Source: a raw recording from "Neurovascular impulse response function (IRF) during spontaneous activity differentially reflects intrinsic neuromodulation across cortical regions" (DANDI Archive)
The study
The authors image the dorsal cortex of awake, head-fixed mice through a wide-field microscope during spontaneous activity, and ask how neuronal activity relates to blood signals, and whether neuromodulation, arousal and cortical region matter.

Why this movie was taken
It is an excerpt from one of many resting recordings, not chosen for its content; it may be uneventful. Male Thy1-jRGECO1a mouse, no stimulus. One of two imaged hemispheres, front up, midline at left; the picture may be rotated or mirrored. Four simultaneous panels of the same field, left to right: neuronal calcium (jRGECO1a), norepinephrine (GRAB-NE), total hemoglobin change (blood volume, rises as vessels dilate), deoxyhemoglobin change. Brighter means more. Mouse (Thy1_280) and sensor are inferred from vessel patterns: the file says Thy1_293 with GRAB-ACh. No pupil or whisking traces are given. The clip runs 0 to 37.4 s; 188 frames, each averaging two 10 Hz frames (0.2 s). Linear grey scales, darkest to white: calcium -1.9 to +7.8% dF/F, norepinephrine -1.9 to +5.7% dF/F, total hemoglobin -3.6 to +2.9 uM, deoxyhemoglobin -4.6 to +3.6 uM. Lightly smoothed; black is outside the mask. Single cells are not resolved; vessel outlines or dimming in panels 1-2 can be artefacts. No spatial scale.

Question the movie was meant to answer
How do calcium, norepinephrine and the two hemoglobin signals vary over time and across the cortex, and how are they related?

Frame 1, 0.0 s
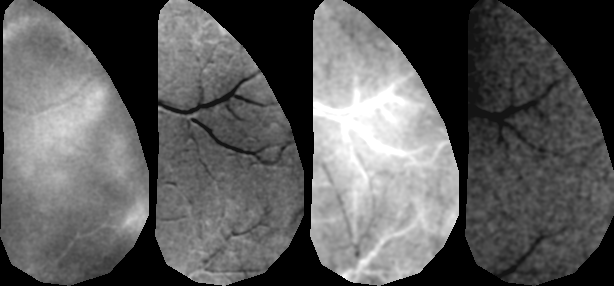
The cortex here is a coupled system: excitatory neurons (Thy1-jRGECO1a calcium), axons from the locus coeruleus that release norepinephrine widely (GRAB-NE), and the vessels that feed and drain the tissue. In other work, active neurons and astrocytes prompt arterioles to dilate within a second or two, and inflow usually exceeds oxygen use, so total hemoglobin rises while deoxyhemoglobin is washed out. Norepinephrine tracks arousal and can also constrict vessels directly. The recording asks how these signals relate when nothing drives the animal but its own changing state.

The clip opens with the cortex already hyperemic. Total hemoglobin is above its reference across most of the tissue and highest along the large branching surface vessels, while deoxyhemoglobin is low everywhere and lowest along much of the same tree and a posterior vessel, as expected if well-oxygenated blood is flushing the drainage. Neurons are moderately active, most strongly in a mid-hemisphere band and a posterolateral patch, whereas norepinephrine is modestly raised and fairly even; its dark vessels are probably absorption by blood. The blood signals are broader than the calcium pattern, so this is probably the delayed response to activity or arousal before the clip, which one frame cannot confirm.

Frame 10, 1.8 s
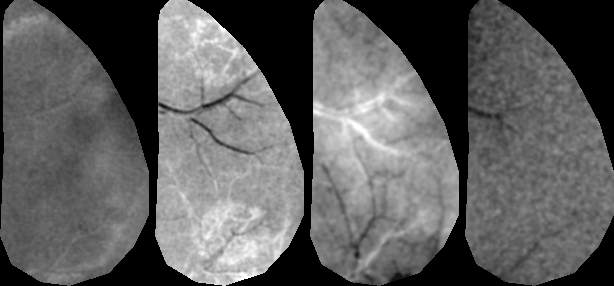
The cortex is leaving its hyperemic state as neuronal activity subsides. Excitatory neurons lose their mid-hemisphere calcium band over about the first second, from roughly 5% to 2% in central tissue. A posterior patch goes briefly quiet near 0.6 s while lateral and posterolateral neurons stay active to about 0.8 s, so the decline is a shifting regional pattern before calcium becomes low and fairly even.

Total hemoglobin holds near +1 uM until about 1.0 s, then falls to its reference by 1.8 s, earliest and furthest at the posterior margin. Deoxyhemoglobin stays low until 1.4 s and only then starts to rise, as expected if waning inflow reduces washout a fraction of a second later.

GRAB-NE stays near 1% until 1.0 s, then climbs to almost 3% as blood volume falls. Locus coeruleus release could be helping arterioles constrict, alongside the loss of neuronal drive. However, the rise gives norepinephrine no lead over volume, and fine vessels now stand out bright in the sensor signal, so lower hemoglobin absorption could account for part or all of it.

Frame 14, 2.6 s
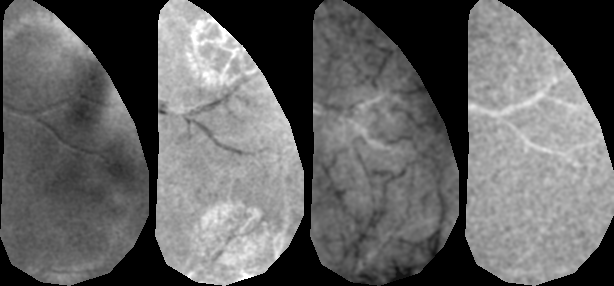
The cortex passes from hyperemia into the opposite state: total hemoglobin falls to about -1.4 uM as deoxyhemoglobin climbs past its reference, fastest in the last 0.2 s. Less oxygenated inflow with continuing oxygen use would do this, and deoxyhemoglobin is following volume by a few tenths of a second.

The large branching vessels now look like veins, because their deoxyhemoglobin flips from lowest to highest. The lateral branches stand out first (by about 2.0 s) and the trunk near the midline last, but the trunk started furthest below the tissue, so this order need not show blood draining medially.

Neurons stay mostly quiet, with a lateral trough, a posterolateral flicker near 2.2 s that is gone by 2.4 s, and rising calcium along the frontolateral margin.

GRAB-NE peaks near 2.4 s at 3.7%, then eases slightly. Its frontal patch exceeds the surrounding tissue by about the same amount as at 0.2 s, so uneven sensor expression is the likelier reason for the patch, and it does not separate release from reduced absorption. Norepinephrine rising during the drop fits vasoconstriction, but waning neuronal drive and falling blood absorption fit as well.

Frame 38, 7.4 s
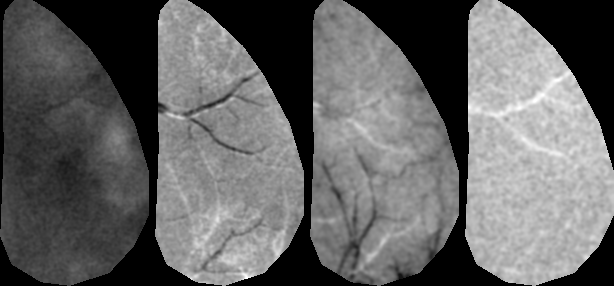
The cortex empties and refills twice, each refilling following a brief, broad calcium pulse. Medial, posterior and posterolateral neurons brighten at 2.8 to 3.2 s and more strongly at 4.6 to 4.8 s, both times when blood volume is near its lowest, while lateral neurons barely join. Total hemoglobin then climbs to about +0.4 uM by 3.8 s, dips to -0.9 uM at 4.6 s, and reaches +0.8 uM at 5.8 s, most around the central veins. Volume peaking about 1 s after each pulse fits neurovascular coupling, but filling begins almost with the pulse and is broader than it, so a shared rhythm is possible. Frontal and lateral neurons fire separately at 4.2 s and a lateral patch remains at 7.4 s.

Deoxyhemoglobin peaks at 3.2 and 4.8 s, falls after each refilling, and is high again by 7.2 s as volume eases. It thus trails volume by a few tenths of a second, as expected of washout.

Long posterior vessels stay lower in total hemoglobin than the tissue and leave almost no deoxyhemoglobin trace, so they are probably arteries.

GRAB-NE is low when volume is high (3.6 and 5.6 s) and high when it is low (4.4 to 5.0 and 7.2 s). Waning norepinephrine could relax arterioles, but hemoglobin absorption would produce the same mirror image.

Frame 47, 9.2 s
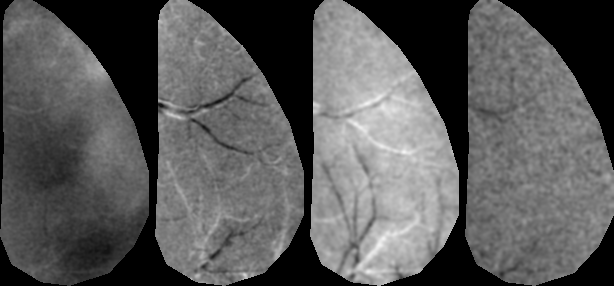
The cortex flips from poorly flushed to well oxygenated, as expected if fresh inflow is outpacing oxygen use. Deoxyhemoglobin stays near +1.2 uM until about 8.2 s, then falls almost uniformly to -1.3 uM by 9.2 s; total hemoglobin rises by about 1 uM between 8.4 and 9.2 s.

Posterior, posterolateral and central neurons brighten together near 8.0 s, about 1 s before volume peaks, which fits neurovascular coupling. Lateral and then frontolateral neurons stay active while medial and posterior tissue falls quiet, yet filling and washout reach all these areas, so a shared drive or systemic change in flow probably contributes.

GRAB-NE drops at 7.6 s while volume is still low, recovers at 8.0 to 8.2 s, and falls again before losing its posterior elevation by 9.2 s. The early drop is too brief to show norepinephrine withdrawal, and absorption by the added blood could produce the later one.

The venous trunk near the midline swings below its surroundings in deoxyhemoglobin by 9.0 s while the branches do not, probably because it swings further rather than earlier. The presumed posterior arteries remain darker than the tissue but gain about 1.1 uM in total hemoglobin, slightly more than the tissue, so they probably dilate with it.

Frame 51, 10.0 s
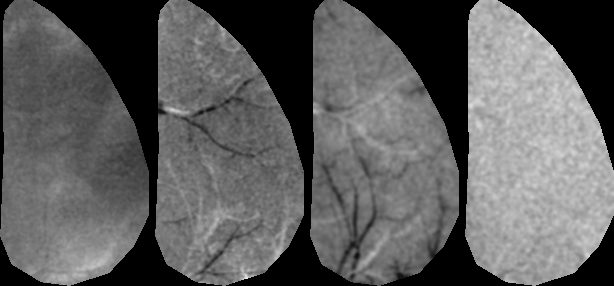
The cortex abruptly loses its well-flushed state, with volume changing before oxygenation. Total hemoglobin falls from +0.6 uM at 9.2 s to -0.9 uM by 10.0 s, and tortuous lateral vessels emerge as low-volume lines by 9.6 s. These are probably small arteries narrowing, which would limit inflow.

Deoxyhemoglobin is lowest at 9.2 s, creeps up to 9.6 s, then rises steeply past its reference by 9.8 s and reaches +0.8 uM by 10.0 s. This step is no faster than the rises at 2.6 and 4.8 s, and it trails the volume fall by about half a second, so reduced washout can explain it. Its near-uniform spread fits a hemisphere-wide change in inflow or arterial oxygen rather than local oxygen use.

Frontolateral and lateral neurons are active to 9.6 s while volume there is falling, so local activity does not set flow at that instant. By 10.0 s they are quiet, and posterior and posterolateral neurons fire in a broad pulse.

GRAB-NE dips to 0.3% at 9.4 s and regains only about 1% by 10.0 s, after volume has fallen. Rising norepinephrine is therefore an unlikely trigger for this loss.

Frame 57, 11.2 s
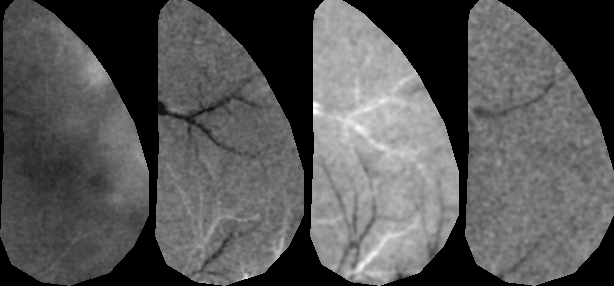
The cortex refills and then washes out, in an order that looks vascular. Total hemoglobin climbs from -0.9 uM at 10.0 s to +0.7 uM at 11.0 s, most in the veins, and the presumed posterior and lateral arteries gain as much as the tissue, suggesting they are relaxing. Deoxyhemoglobin keeps rising to about 10.2 s in tissue and 10.4 s in the venous trunk, then both fall; by 11.2 s tissue is near -1.3 uM and the trunk and frontolateral branch are below it. Oxygenation following volume by a few tenths of a second, with the trunk about one frame behind tissue, fits fresh inflow reaching the drainage.

Posterior and posterolateral neurons, active at 10.0 s, fall quiet by 10.6 s, and volume peaks about 1 s after that pulse, so it could have helped drive the refilling. Frontolateral and lateral neurons activate from 10.6 s, after refilling began. Quiet frontal and medial tissue refills too, so local activity cannot be the only cause.

GRAB-NE falls sharply to 10.8 s as volume climbs, then partly recovers while volume still rises. Blood absorption alone explains that rebound poorly, and waning norepinephrine could aid dilation, though so brief a dip may be partly artefact.

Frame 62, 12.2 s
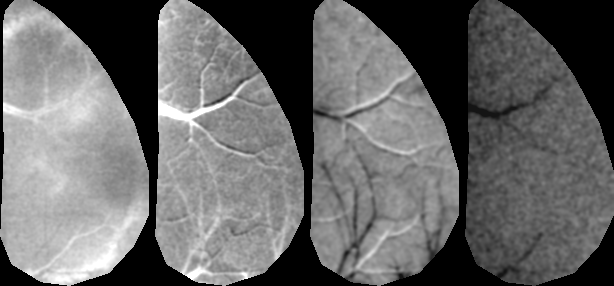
Excitatory neurons switch from local to near-global activity, probably as the mouse becomes aroused or starts to move. Frontolateral and lateral neurons fall quiet by 11.6 s; calcium then rises across the hemisphere from 11.8 s and is still climbing at 12.2 s. It is strongest along the posterolateral margin, with patches in central and frontolateral tissue, while a lateral area that was active at 11.4 s now lags.

GRAB-NE rises clearly only at 12.2 s, after calcium. This fits locus coeruleus release joining a state change, but the central vessels abruptly become bright with dark edges, and similar pairing appears in total hemoglobin. The brain has probably shifted slightly, so the size of the norepinephrine rise is uncertain.

Blood volume drifts down from its 11.2 s high, so no dilation has yet followed the neuronal surge, as expected from the vascular delay. Deoxyhemoglobin's sudden drop at 12.2 s, deepest frontally and in the venous trunk, comes without added volume, so movement may contribute as much as washout.

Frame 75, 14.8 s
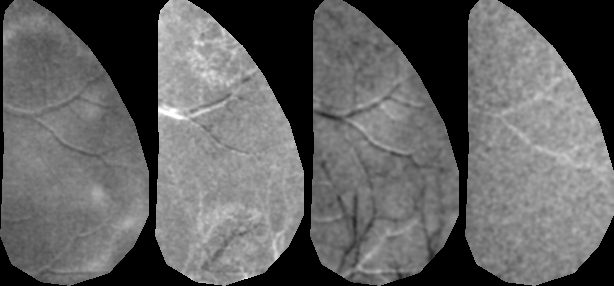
The cortex goes from strong regional activation to low blood volume, with a local vascular response in between. Excitatory neurons fire in two crests: posterolateral tissue leads at 12.2 to 12.4 s, then a frontolateral to central band peaks near 12.8 to 13.0 s at almost 7%, while lateral neurons are recruited least. Calcium is about 2% by 14.0 s, then rises again across the hemisphere at 14.6 s. Central total hemoglobin stands about 1.2 uM above the tissue average at 13.4 to 14.0 s, more than twice its excess before the burst, and overlaps the band, so local neurovascular coupling is plausible. Posterolateral tissue shows no comparable lasting patch; its brief relative gain near 12.8 s coincides with displaced vessel outlines.

GRAB-NE falls back by 12.6 s, so its rise at 12.2 s was probably mostly movement. A sustained rise runs from 13.4 s to 3.5% at 14.6 s, after peak calcium, while tissue volume falls to -1.2 uM. This fits release after arousal with surrounding constriction, but reduced absorption would give the same pairing.

Deoxyhemoglobin is lowest at 13.2 to 13.8 s, deepest in the venous trunk, then rises broadly by 14.4 s after volume has dropped. The lateral branch turns high before the trunk, which had further to climb.

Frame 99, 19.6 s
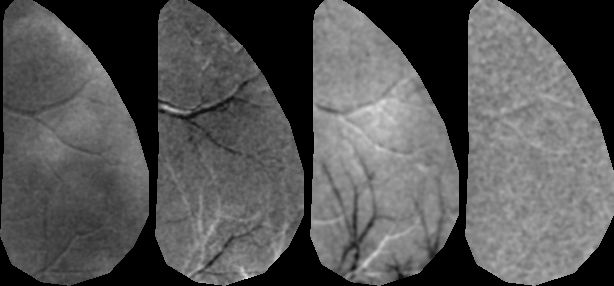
The cortex swings repeatedly between low and refilled blood volume, ending well filled. Excitatory activity alternates between two territories. Lateral neurons fire at 15.6 to 15.8 s and 18.0 s; between these, a broad pulse lights medial, central and posterolateral tissue at 16.4 to 16.8 s, and another at 18.6 to 19.2 s that settles into a frontolateral to central patch.

Both broad pulses begin with total hemoglobin near its lowest (-1.7 uM at 16.6 and 18.6 s), and volume peaks about 0.8 s later, at 17.4 and 19.4 s. Central tissue also gains more than its surroundings, so local coupling adds to a hemisphere-wide rise. That the filling reaches quiet tissue too leaves room for a shared systemic rhythm.

GRAB-NE is high at 14.8, 16.6 and 18.4 s and low at 17.2 to 17.6 and 19.6 s, opposite to volume each time. This fits norepinephrine-driven constriction and release, although absorption by the added blood would push GRAB-NE the same way.

Deoxyhemoglobin peaks at 16.8 and 18.8 s, just after each volume trough, and falls as refilling proceeds, so it repeatedly trails volume by a few tenths of a second, consistent with washout. The presumed posterior arteries stay darker than tissue at 19.6 s but have gained about as much volume as it since 18.6 s.

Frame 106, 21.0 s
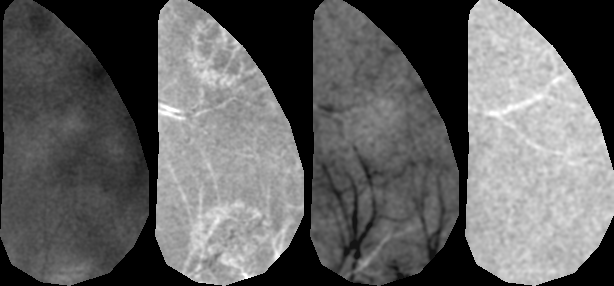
The cortex swings from well filled to low volume as a brief burst of lateral neuronal activity dies away and norepinephrine returns. Excitatory activity moves along the lateral margin: a frontolateral spot at 19.8 s, lateral tissue at 20.0 s and two lateral to posterolateral patches at 20.4 s. By 21.0 s calcium is low nearly everywhere.

Total hemoglobin falls from 20.0 s, including over these active regions, so local activity cannot counter the hemisphere-wide decline at that time. A central patch loses volume more slowly, possibly a remnant of earlier local dilation.

GRAB-NE rises over the same frames, with frontal and posterior patches by 20.6 s. This fits constriction but gives norepinephrine no clear lead, and the patches recur at the same sites, as uneven sensor expression would make them. The venous trunk's GRAB-NE brightness is suspect: it fades at 21.0 s as trunk deoxyhemoglobin rises, while tissue GRAB-NE stays high, making a purely absorptive rise less likely.

Deoxyhemoglobin bottoms at 20.0 s, a few tenths of a second after the fullest volume, then climbs steeply to +1.5 uM by 21.0 s, as expected after waning inflow. The medial trunk emerges above tissue last, having fallen furthest below it, so its timing does not establish a drainage sequence.

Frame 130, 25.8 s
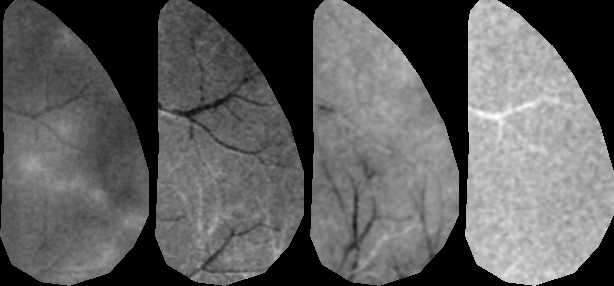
The cortex goes through two cycles of low and refilled blood volume, and norepinephrine again runs roughly opposite to volume. Total hemoglobin rises from -1.4 uM at 22.6 s to -0.2 uM at 23.6 s, falls to -1.6 uM at 24.8 s and recovers by 25.8 s. GRAB-NE is near 3% at 22.0 to 22.6 s, lower during the first filling, partly restored at 25.0 to 25.4 s and lowest at 25.8 s. This fits constriction and release as well as changing absorption, and gives norepinephrine no lead. The branching veins also end dark in GRAB-NE while rich in deoxyhemoglobin, so oxygenation-dependent absorption probably deepens the final dip there.

The presumed posterior arteries gain as much volume as tissue in each refilling, so they probably dilate with it.

Lateral neurons fire at 21.8, 22.4 and 24.6 to 25.0 s. After the last two, lateral tissue gains about 0.5 uM relative to its surroundings within 1 s, a modest local vascular response, although the first has none. By 25.6 s lateral neurons are quiet and a medial-to-posterolateral band is active as volume begins to rise.

Deoxyhemoglobin falls after the first filling and is still near +1 uM at 25.8 s, with volume just rising, so washout again trails inflow.

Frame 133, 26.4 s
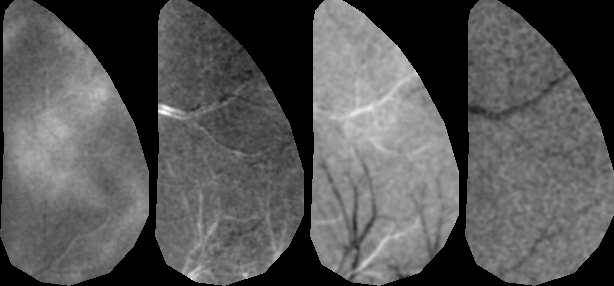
The cortex completes its refilling and becomes well oxygenated as a new burst of excitatory activity begins. The medial-to-posterolateral calcium band fades by 26.0 s, then central neurons reactivate from 26.2 s and are strong at 26.4 s, along with a frontolateral patch. Total hemoglobin has already climbed across the hemisphere by then, so this burst cannot have started the filling; the broad band at 25.6 s, about 0.6 s before volume levels off, may have contributed. The presumed posterior arteries remain darker than tissue but gain volume with it.

Deoxyhemoglobin drops steeply between 26.0 and 26.2 s, almost everywhere at once, and the veins flip from highest to lowest by 26.4 s. It falls a few tenths of a second after volume rises and continues down, so washout fits. Its uniformity suggests a hemisphere-wide change in flow or arterial oxygen, and in other work breathing can raise cortical oxygenation even with local hyperemia blocked [PMC6893036].

Tissue GRAB-NE declines further, mainly frontally, consistent with waning norepinephrine and relaxing arterioles or with absorption by the added blood. Its veins brighten as their deoxyhemoglobin falls, pointing to oxygenation-dependent absorption or imperfect correction, and the trunk's paired lines suggest slight movement.

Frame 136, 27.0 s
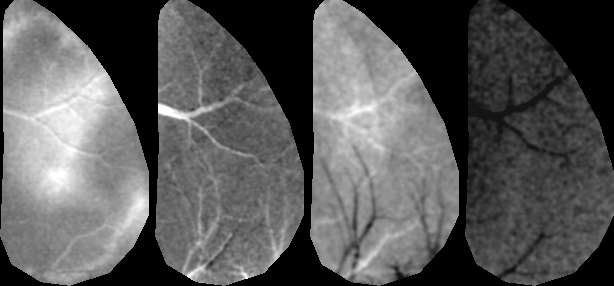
Excitatory neurons turn the central burst into a strong, structured activation, probably as the mouse becomes more aroused or moves. Calcium climbs through 27.0 s in a band from frontolateral to central tissue, in a focal patch behind it and along the posterolateral margin, while medial frontal and lateral neurons are recruited less. This resembles the 12.2 to 13.0 s burst, so the same network may be recruited again.

Total hemoglobin of the hemisphere barely changes, but central tissue and the tissue under the focal patch both gain relative to their surroundings from 26.4 s, the patch by about 0.4 uM. Around the central venous branches the gain is visible by 27.0 s. Early local dilation is therefore plausible. The presumed posterior arteries and the posterolateral margin show no such gain.

Deoxyhemoglobin falls steeply to about -3.2 uM by 27.0 s, tissue and veins together. Volume had already refilled, so faster flow could be washing it out, although breathing or arousal-related changes in arterial oxygen would act as uniformly. The same veins brighten in calcium and GRAB-NE as they lose deoxyhemoglobin, suggesting imperfect blood correction. GRAB-NE in tissue jumps at 26.8 s, when vessel outlines are also displaced, and falls back by 27.0 s, so it does not establish norepinephrine release.

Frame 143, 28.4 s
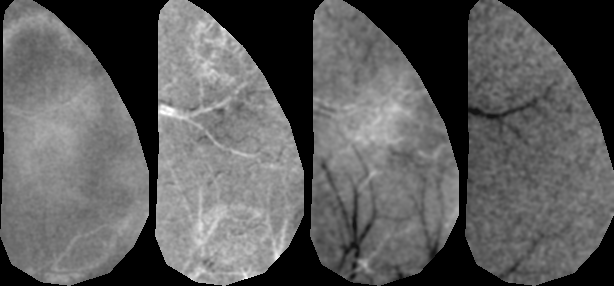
Excitatory neurons reach the peak of their burst and subside, leaving a local pocket of retained blood volume. Calcium exceeds the display range in part of the central band at 27.2 s, dips at 27.4 s, returns at 27.6 s with a frontolateral focus, and declines to about half its peak by 28.4 s, still above its pre-burst level across the hemisphere.

Total hemoglobin falls frontally and posteriorly after 27.8 s, and the presumed posterior arteries look low again, but central-lateral tissue stands about 1.5 uM above average at 27.8 to 28.2 s. This is 0.6 to 1 s after peak calcium and overlaps the band, so local neurovascular coupling is plausible. The rear of the band gains a smaller excess at 27.6 to 27.8 s, whereas the active posterolateral margin gains no patch of its own, as at 13.6 s.

GRAB-NE rises from 1.2% at 27.6 s to 2.4% at 28.4 s as volume declines, as after the earlier burst. Norepinephrine release after the burst with surrounding constriction would fit, but lower absorption would give the same pairing, and paired vessel edges suggest movement. Deoxyhemoglobin bottoms near 27.6 s, then recovers in tissue while the trunk, which fell furthest, stays low.

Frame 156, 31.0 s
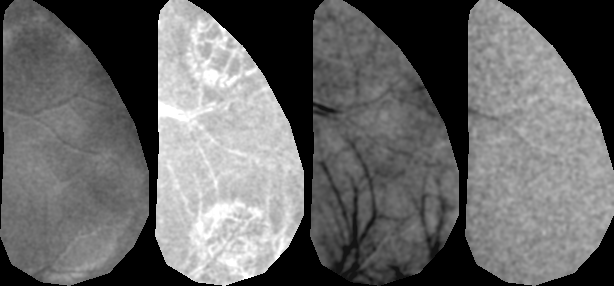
The cortex swings from low to partly refilled and back to low blood volume, with GRAB-NE as its rough mirror image: 3.5% at 28.8 s, near 1.6% at 30.2 s, and 4.1% at 31.0 s. Its frontal and posterior patches recur in the same places, so they probably reflect uneven sensor expression. Presumed posterior arteries fill with tissue to 30.0 s and empty with it by 31.0 s, fitting constriction. However, volume drops within 0.4 to 0.6 s alongside GRAB-NE, whereas norepinephrine-driven constriction should lag; blood absorption or a systemic fluctuation may link them.

Excitatory neurons flare again at 28.8 s in the pattern of the preceding burst, about 5% in central tissue and as strong along the posterolateral margin, then subside by 29.8 s. Volume climbs from -1.3 to -0.3 uM over the following second, so the flare may help drive the refilling. A lateral focus follows at 29.8 to 30.6 s without a clear local volume gain by 31.0 s. Calcium brightens broadly again at 31.0 s with volume low, so its uniform part may be imperfect blood correction.

Deoxyhemoglobin peaks at 29.2 s, is low again by 30.2 s after refilling, and rises by 31.0 s, trailing volume by a few tenths of a second; the trunk follows tissue and swings further.

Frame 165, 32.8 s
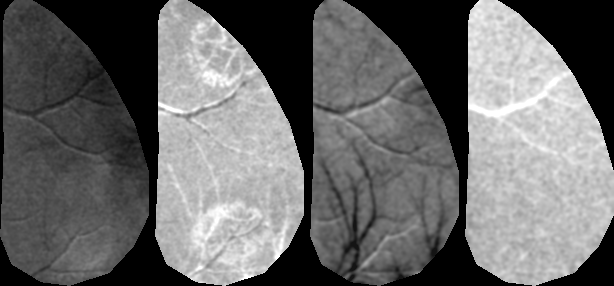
The cortex partly refills, loses volume again and barely recovers. A broad calcium pulse opens the interval: medial and central neurons reach about 2.5% and the posterolateral margin 4% at 31.2 s, with volume at its lowest (-1.8 uM), and all are quiet by 31.6 s. Total hemoglobin then rises to about -0.9 uM by 31.8 s, which fits coupling to the pulse, and is back near -1.4 uM by 32.4 s. Lateral neurons are active from 31.4 to 32.4 s and fade by 32.6 s; volume over them falls through 32.4 s and the later small rise is widespread, so no local vascular response is evident yet.

GRAB-NE falls from 4.1% at 31.0 s to 1.5% at 32.0 to 32.2 s, then climbs to 2.5% at 32.6 s and 3.6% at 32.8 s although volume is no lower than at 32.4 s. Less absorption by blood explains that last step poorly, but it is a single frame, so it does not establish release.

Deoxyhemoglobin jumps by 31.2 s, peaks at 31.4 s in tissue and to 31.6 s in the veins, dips near 32.2 s, then is high again at 32.8 s. This is the usual delayed inverse of volume. The same veins darken in calcium at both peaks, suggesting incomplete correction for deoxyhemoglobin absorption.

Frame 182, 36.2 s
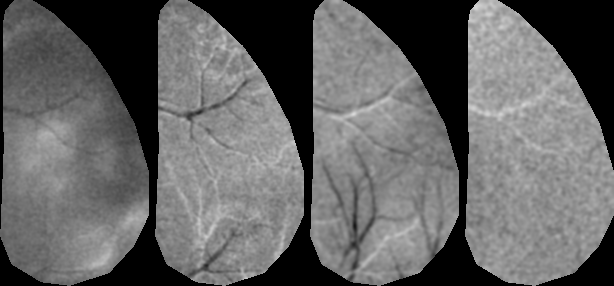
The cortex stays at low blood volume for about two seconds and then refills in two steps after a broad calcium pulse. Total hemoglobin hovers between -1.1 and -1.7 uM to 35.2 s, rises to about -0.7 uM at 35.4 to 35.6 s, dips, and reaches -0.3 uM at 36.2 s. The presumed posterior arteries gain as much as the tissue.

Excitatory neurons alternate between two territories. Frontolateral and lateral groups fire from 33.2 to 33.8 s and frontolateral neurons again at 34.4 to 34.6 s, over a quiet center; at 34.8 to 35.2 s medial, posterior and posterolateral neurons are active and lateral ones quiet. The first refilling follows this pulse by about half a second. By 36.2 s a central patch and the posterolateral margin are strong, resembling the onsets at 12.2 and 26.4 s, again after refilling began.

GRAB-NE does not clearly lead. It stays near 3% to 33.8 s, dips to 1.8% at 34.2 s while volume also dips, returns to 3.1% at 34.8 s, and then falls as the tissue refills. The joint dip fits neither constriction nor simple absorption, while the later fall fits both.

Deoxyhemoglobin peaks at 33.0 s, holds near +1 uM to 35.2 s, then falls to its reference as volume returns; veins remain above tissue at 36.2 s, as expected if washout is incomplete.

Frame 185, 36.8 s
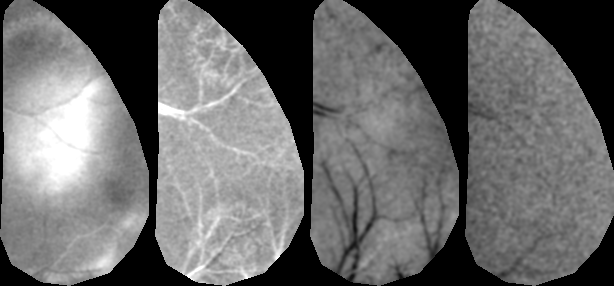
Excitatory neurons turn the central activity into the third strong burst of the clip, probably with movement or arousal. Calcium intensifies in central and medial tissue by 36.4 s while lateral neurons stay dim, exceeds the display range by 36.6 s, then spreads to the frontolateral margin by 36.8 s. The posterolateral margin stays active. As at 13.0 and 27.2 s, medial frontal and lateral neurons are only weakly recruited, supporting a recurring network.

Total hemoglobin drops by about 1 uM across the hemisphere by 36.4 s. Against this, a faint central-lateral excess grows to about 0.6 uM by 36.8 s and may be early local dilation.

Deoxyhemoglobin falls by 1.3 uM in the same 0.2 s, and the venous trunk flips below tissue while its lateral branch stays high. The preceding refilling could be washing it out with the usual short delay, as in earlier cycles, but the coinciding volume drop and paired trunk edges suggest that movement contributes.

The veins' simultaneous GRAB-NE flip is therefore suspect. Tissue GRAB-NE also rises at 36.8 s without further volume loss, so norepinephrine release after the neuronal onset is plausible but not established from one frame.

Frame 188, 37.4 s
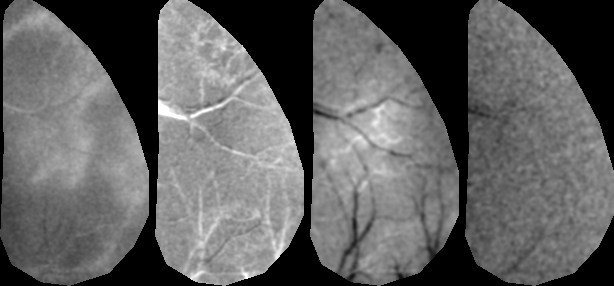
Excitatory neurons wind down their burst, and the vessels beneath it begin a local dilation. Central calcium falls by more than half within 0.6 s, from 7.7% to 3.3%, lasting longest along the burst's lateral and frontolateral edge, where it is still near peak at 37.0 s; at 37.4 s it remains above its pre-burst level.

As the neurons subside, total hemoglobin rises in a central-lateral patch, from about 0.6 to 1.5 uM above the tissue average. From 37.2 s it resolves into fine bright branches, probably small arterioles filling, while the large veins stay low. The distal ends of the presumed posterior arteries also brighten while their trunks remain low, fitting dilation that begins near the active tissue; in other work, activity-evoked dilation spreads from arterioles back to upstream pial arteries [PMC7481125]. The rise follows peak calcium by about half a second and overlaps it, as after the two earlier bursts, so it is the clip's clearest support for local neurovascular coupling. The posterolateral margin again gains no such patch and loses volume relative to its surroundings.

GRAB-NE dips and rebounds, with dark-edged veins suggesting movement, so release remains unestablished. Deoxyhemoglobin, already low everywhere, shows no matching local drop by the clip's end.

